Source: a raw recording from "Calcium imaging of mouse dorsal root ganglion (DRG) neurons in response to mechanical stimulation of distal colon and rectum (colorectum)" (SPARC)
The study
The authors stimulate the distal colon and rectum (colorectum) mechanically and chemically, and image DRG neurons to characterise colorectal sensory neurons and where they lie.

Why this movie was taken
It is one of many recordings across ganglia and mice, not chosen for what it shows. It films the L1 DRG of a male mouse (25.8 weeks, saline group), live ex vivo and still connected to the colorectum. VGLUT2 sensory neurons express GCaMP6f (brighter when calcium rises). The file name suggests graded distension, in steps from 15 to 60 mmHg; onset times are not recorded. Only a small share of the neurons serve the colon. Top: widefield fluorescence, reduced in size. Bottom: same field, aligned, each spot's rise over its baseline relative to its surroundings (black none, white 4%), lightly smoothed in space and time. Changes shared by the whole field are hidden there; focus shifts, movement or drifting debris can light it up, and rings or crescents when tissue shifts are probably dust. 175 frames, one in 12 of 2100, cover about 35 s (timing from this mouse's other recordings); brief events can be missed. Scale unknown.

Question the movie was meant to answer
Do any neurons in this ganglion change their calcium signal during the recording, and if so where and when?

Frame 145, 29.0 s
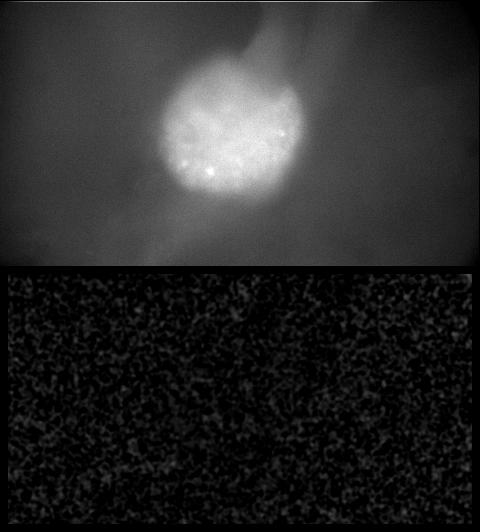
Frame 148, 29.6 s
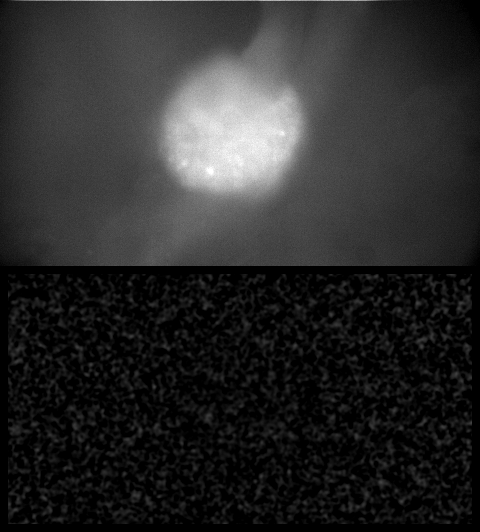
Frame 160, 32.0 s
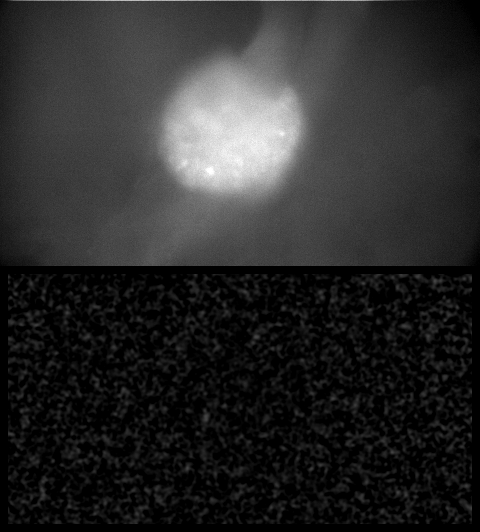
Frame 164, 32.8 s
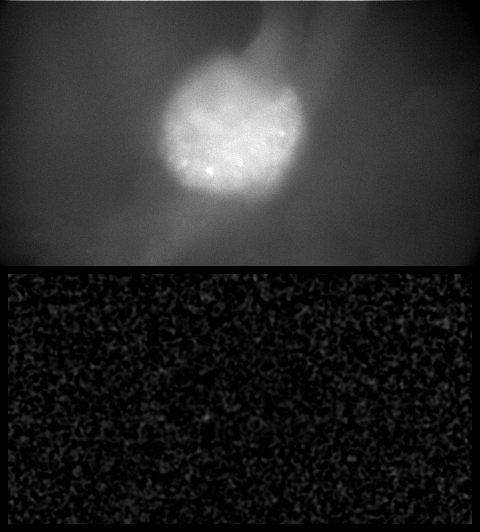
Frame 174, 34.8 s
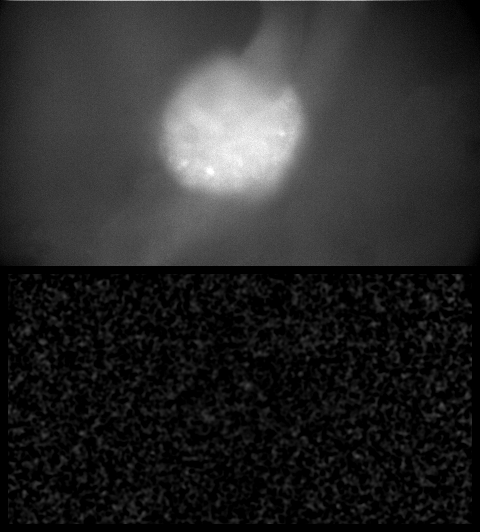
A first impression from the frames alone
One neuron probably raises its calcium for about eight seconds, outlasting the last probable distension step. Seen in frames: a compact, soma-sized spot rises from about 26.3 s while the tissue is still. It survives the release near 29.0-29.2 s, peaks at a little over 1% near 30.8 s, and is still about 0.5-0.9% above baseline in the last seconds. It is visible at 31.0, 32.8, 33.0 and 34.0 s. Established: a GCaMP6f transient from one short burst clears within about a second. Inference: repeated low-rate spiking is likely. The late onset within the step and the persistence after release do not fit an afferent that simply codes wall stretch. After-discharge, gut contraction or spontaneous firing are alternatives.

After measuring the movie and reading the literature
One nerve cell's slow glow outlasts gut stretch
One spot the size of a nerve cell in a mouse spinal ganglion brightens during the last probable gut stretch and stays bright for about six seconds after it ends, but this happened in one of two stretch recordings and the same spot also brightened once in a fluid-flow recording, so a link to the stretch is not shown.

The first reader saw one cell in an L1 dorsal root ganglion brighten late and stay bright after the last probable distension step. That brightening is there: one spot, one event. In the raw fluorescence a compact, soma-sized spot is near baseline until about 26 s, rises to 0.7% while the tissue is still, averages 1.55% around 31 s and is still at 1.1% near the end. It outlasts the release by about six seconds, until the file ends.

The steeper part coincides with a tissue shift and focus change at 29.0-29.2 s. In the release gap at 22.5-23.9 s the ganglion sat in about the same place and the spot was dark; against that gap the rise is 1.44%, three times any other local peak. A harsher regression over the whole movie, which can also remove real late signal, absorbs 48% of the variance and leaves 0.45%, matched by 2.1% of other positions. I keep about 10% for an artefact. Sampling one frame in 12 could merge bursts but not invent the plateau.

What could not be tested comes first in judging the cause: there is no pressure record, no full-rate trace and no nerve block. The one repeat available, the second distension movie, came out against a distension response: nothing happened at the last step or release, although it is probably another focal plane. Across the four movies of this ganglion the spot has a clear slow event in two, both in layer 1: this one and a shear movie at 6.2-8.2 s. In the two layer-2 movies it is borderline after motion correction. Another spot, B, passes the same peak test in four of four movies and C in two of four clearly.

Irregular ongoing activity is therefore my leading account, at about even odds. It is not secure: both clear events fall near probable stimuli, so a mechanosensitive afferent with a delayed or outlasting response keeps about 30%. That the spot is a neuron rests on the reporter line and its size. Repeated firing is inferred from published GCaMP6f recovery within 1-2 s.

The laboratory's papers describe evoked responses and I found no such case in what I read. Spontaneous calcium activity in sensory ganglia is known, in about 10% of neurons in control mice. What is left is one further example in a colon-attached L1 ganglion. An L6 spot that rises after release in a zymosan mouse is a lead, but motion terms explain most of its variance.

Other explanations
1. Mechanosensitive colorectal afferent with a delayed or outlasting response (after-discharge, or firing from a gut contraction), about 30%. For: A's 2 clear events of 2 fall near probable stimuli. Against: 0 of 1 repeat in the other distension movie, no rise in the first three steps of main, about 2 s of silence at the start of the last step. Delayed coding of the top pressure is not excluded.
2. Focus or movement artefact, about 10%. For: the steeper part coincides with the 29.0-29.2 s shift and focus change, and whole-movie regression absorbs 48% of the variance. Against: the rise starts while still, the matched-position gap shows none, and a residual remains.
3. Slow calcium change without spikes, or signal from a non-neuronal or out-of-focus cell, about 8%. Single spikes exceed 3.5% and last about 1.3 s in the methods paper; none is resolved here.
4. Dust or drifting debris, about 2%. Against: fixed centroid, no ring, separate from the two dust rings, event at the same tissue place in another movie.

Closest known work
Nearest: PMC11017743 (opened): spontaneous calcium activity in L4 DRG somata in vivo with GCaMP6s; 91.9% of such transients in CFA animals blocked by nerve lidocaine; 10.2% of neurons predicted active in control mice. Same kind of event if A is spontaneous; left as new is only one example in an L1 ganglion attached to the colorectum, without their nerve-block proof.
PMC7991386 (opened): same group, preparation and stimuli; describes evoked transients; no post-release case in what I read.
PMC6513768 (opened): same group, lumbosacral DRG; GCaMP6f returns to baseline within 1-2 s and summates above 0.5 Hz; L5-S1, not L1.
PMC6971316 (opened by keyword): mouse lumbar splanchnic multiunit recording; discharge returns to baseline after phasic distension; a single exception would not show there.
PMC3791392 (opened by keyword): ongoing calcium transients in colorectal afferent endings under maintained stretch; terminals, not somata.

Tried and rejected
My first wording, that three cells flicker regardless of stimulus, was too wide: after motion regression A is clear in 1 of 3 other movies and C in 2 of 4, so it is withdrawn. Focus/shift as the whole explanation (residual remains). Dust. One shared optical cause for A, B and C. Distension locking of A across both movies (not reproduced). L6 and T12 controls gave no clean step-locked reference cell: most top L6 traces sit on dust rings and T12 showed mainly noise plus one upward-drifting spot. So my method is not validated on a known evoked distension response; it does recover compact events elsewhere, such as C in Lyr2_2. 
Processing: the 1-in-12 sampling cannot create an 8-s plateau from noise but hides spikes and could merge separate bursts; spatial smoothing is not the cause, since an unsmoothed disk minus annulus keeps a reduced residual. The bottom panel shows the spot too, but is itself a processed view.

